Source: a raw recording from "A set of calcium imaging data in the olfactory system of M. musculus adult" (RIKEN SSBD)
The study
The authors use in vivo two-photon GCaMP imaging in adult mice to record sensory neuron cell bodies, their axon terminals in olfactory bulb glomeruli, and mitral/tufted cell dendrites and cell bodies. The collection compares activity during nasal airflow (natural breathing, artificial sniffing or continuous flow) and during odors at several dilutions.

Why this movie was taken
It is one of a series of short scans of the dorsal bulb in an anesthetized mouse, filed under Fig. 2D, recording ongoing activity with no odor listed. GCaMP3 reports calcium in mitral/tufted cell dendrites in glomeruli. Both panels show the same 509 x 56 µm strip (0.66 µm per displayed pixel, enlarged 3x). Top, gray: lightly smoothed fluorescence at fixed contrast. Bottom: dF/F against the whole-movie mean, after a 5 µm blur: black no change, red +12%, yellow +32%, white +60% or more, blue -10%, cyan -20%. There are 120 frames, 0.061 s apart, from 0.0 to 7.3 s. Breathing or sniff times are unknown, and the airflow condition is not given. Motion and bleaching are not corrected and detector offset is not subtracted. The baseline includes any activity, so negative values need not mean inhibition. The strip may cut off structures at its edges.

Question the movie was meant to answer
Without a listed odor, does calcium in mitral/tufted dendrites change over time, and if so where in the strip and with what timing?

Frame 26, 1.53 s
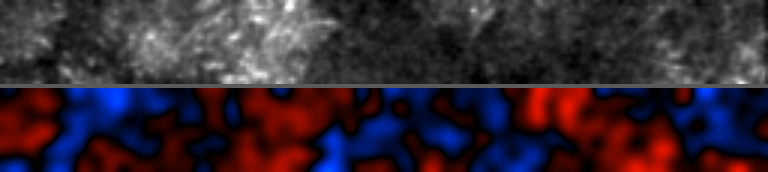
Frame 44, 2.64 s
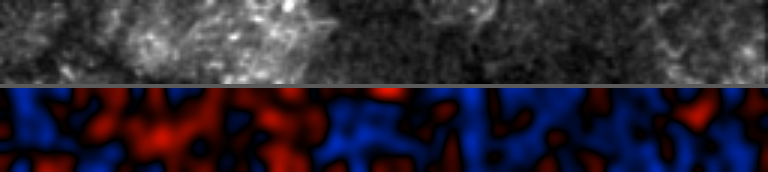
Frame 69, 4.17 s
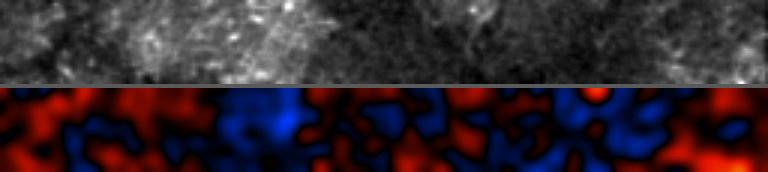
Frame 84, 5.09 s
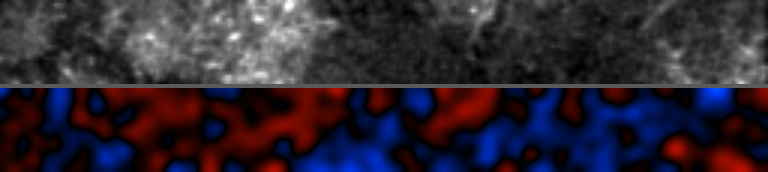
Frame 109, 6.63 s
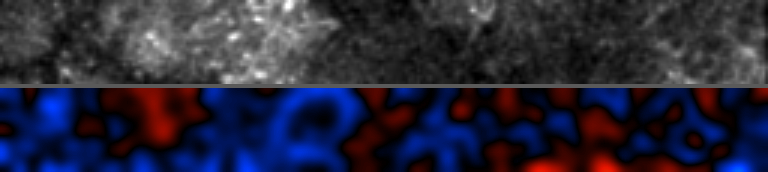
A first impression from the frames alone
A small neighbouring neuropil often runs opposite to the main rhythm. The notes did not treat this tissue separately. It is raised while the rounded patch is in a trough at 0.80, 1.41, 1.53, 2.88, 3.93 and, more weakly, 4.36 s. It is below its mean while the patch is raised at 2.64, 3.74, 5.83, 6.26, 6.63 and 6.87 s. The relation is not fixed: both are up at 0.18-0.25, 1.66 and 4.17 s, and both are low at 5.40 and 6.01 s. The dark gap suggests a separate glomerulus (inference). In other work, glomeruli and mitral versus tufted cells lock to different phases of breathing. A delay of about half a cycle, or inhibition by periglomerular or short-axon cells driven by the stronger neighbour, could produce opposition. A bulb tilting through focus with each breath could also do it. The mixture of opposed and shared cycles suggests either variable coupling or a second, slightly different rhythm. The frames were chosen by eye from contact sheets, so the relation needs the full trace.

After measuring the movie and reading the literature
Small neuropil mostly ignores, not opposes, its neighbour
In an anesthetized mouse's smell centre, a small patch of nerve-cell branches that seemed to run opposite to its pulsing neighbour was actually opposed in only 7 of 20 cycles and mostly showed its own irregular changes.

What cannot be tested comes first: there is no breathing trace, calcium-insensitive marker, receptor block or repeat of this field. The tests that could be run went against 'often opposite' for this tissue.

The rounded patch of mitral/tufted neuropil pulses at about 2.85 Hz, about 11% in amplitude. This is a plausible breathing or sniff rate, but that is inferred. The first reader saw a small neuropil at the near end, across a dark gap, often up when the patch was down.

Most of the listed frames were read correctly. Over the whole trace, though, the two have opposite signs in 36 of 78 frames with a large patch signal, about chance. Cycle by cycle, their correlation is negative in 7 of 20 and below -0.5 in none. Three control regions follow the patch in 20 of 20 cycles. The small neuropil has no detectable 2.85 Hz line (0.59%, p=0.54).

Several results limit this. The small neuropil rises slightly with the patch (1.9% per cycle, p=0.03; 14 of 20 cycles), so it is weakly coupled or receives light from its neighbour; the effect is strongest at its edge. If 10-15% of the patch signal leaked in, a hidden opposed signal would appear (p=0.06 to 0.003), but at 5% nothing would. Opposition below about one fifth of the patch signal would be missed. In the later part of the movie 18 of 33 raw frames are opposed, falling to 14 after removal of slow changes.

The small neuropil has its own irregular signal (halves agree, r=0.56-0.66) and declines over the movie. Measured lateral motion is far too small to cause its changes; axial motion is untested. Choosing still frames against a whole-movie mean could have produced the apparent opposition.

In the three other movies, 8 of 12 regions carry the local rhythm and 4 do not, at least one per movie. One of those 4 steps the opposite way in 14 of 19 cycles, not significantly (p=0.07). In the main movie a different, dim mid-strip region opposes the patch in 17 of 20 cycles, but its line test fails (p=0.07), so it is only a lead.

The nearest opened paper, PMC7378796, already reports locked and unlocked output neurons without odor under anesthesia. The source paper was not found. A half-rate response is possible but its direct test failed (p=0.09). The finding is best read as an ordinary, weakly coupled neighbour.

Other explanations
1. Weak true coupling in phase with P, or optical bleed from P. For: step +1.9%, p=0.03, rising toward the edge; against: no line, p=0.54. About 10%, compatible with the main reading.
2. Half-cycle delay. Against: nominal phase +7°, no line, 7 of 20 cycles negative. About 2%.
3. Lateral inhibition of N by P. Against: gain +0.065 (CI -0.02 to +0.11). For: assumed bleed of 0.15 x P would expose r=-0.31. No receptor or circuit test possible. About 6%.
4. Motion. Measured lateral shifts of about 0.1 µm predict only 0.04% change in N against 4.3% seen, r=0.01. P does correlate with lateral shift (r=0.48), but prediction for P is 0.03% against 8.6%. Axial motion untested. About 3%.
5. Noise alone. Halves agree at r=0.56-0.66. About 4%.
6. Every-second-cycle response. 2:1 locking p=0.004-0.07 by band and null; against: odd-even test p=0.09, alternation in 56%, frequency chosen after the fact, largest-peak p=0.47. About 5%.

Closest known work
Nearest opened: PMC7378796, anesthetized mice, baseline sniff-locking without odor, two-photon GCaMP6f: 67.5% of 1,278 tufted and 17.8% of 1,770 mitral cells lock, the rest do not, with differing phases. Same: locked and unlocked output-neuron signals without odor. Differs: cell bodies with a sniff record, not adjoining dendritic neuropils. Left as new: only this one adjoining pair; no new principle.
PMC6597857 (opened): clean-air inhalation excited 9.5% of superficial tufted and 0 of 89 mitral cells and suppressed 21 of 231 and 2 of 89. Differs: slow artificial inhalations, cell bodies.
PMC3610170 (opened): sniff-locked M/T fluorescence in anesthetized GCaMP2 mice; two-photon glomerular signals spatially confined. Differs: mostly odor responses.
PMC5179112, PMC6367436, PMC8059884: abstract openings only; respiration-gated activity, sparse lateral inhibition, diverse inhalation-linked drive.

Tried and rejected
Averaging and display: the movie is smoothed (frame-noise correlation 0.72 at 1 column, 0.07 at 3), so in-plane blur cannot carry P to most of N; it can at columns 18-20. Region averages could hide opposed sub-parts, but six ROI choices give r=+0.19 to +0.27. The whole-movie baseline plus the decline makes early frames look raised and late ones low: after high-pass, 5.83 and 6.26 s change sign. Choosing still frames could have produced the claim. Saturation about 0.03%; no repeated frames. N and P share rows, so scan delay should not oppose them (line direction inferred).
Replaced tests: phase-randomised locking test (keeps the 2.84 Hz line) and circular-shift 2:1 test.
Side lead, not the claim: a dim mid-strip region (columns 165-205) correlates negatively with P in 17 of 20 cycles (9 below -0.5; step -4.2%, p=0.0017), so weak opposition may exist elsewhere in this movie. Against: line p=0.07, shift-null p=0.19 (weak for a periodic signal), found after the fact, one of 15 blocks reaches p=0.0014 and neighbours are weaker. Lateral motion predicts 0.06% against 5.6%; axial motion and identity untested.

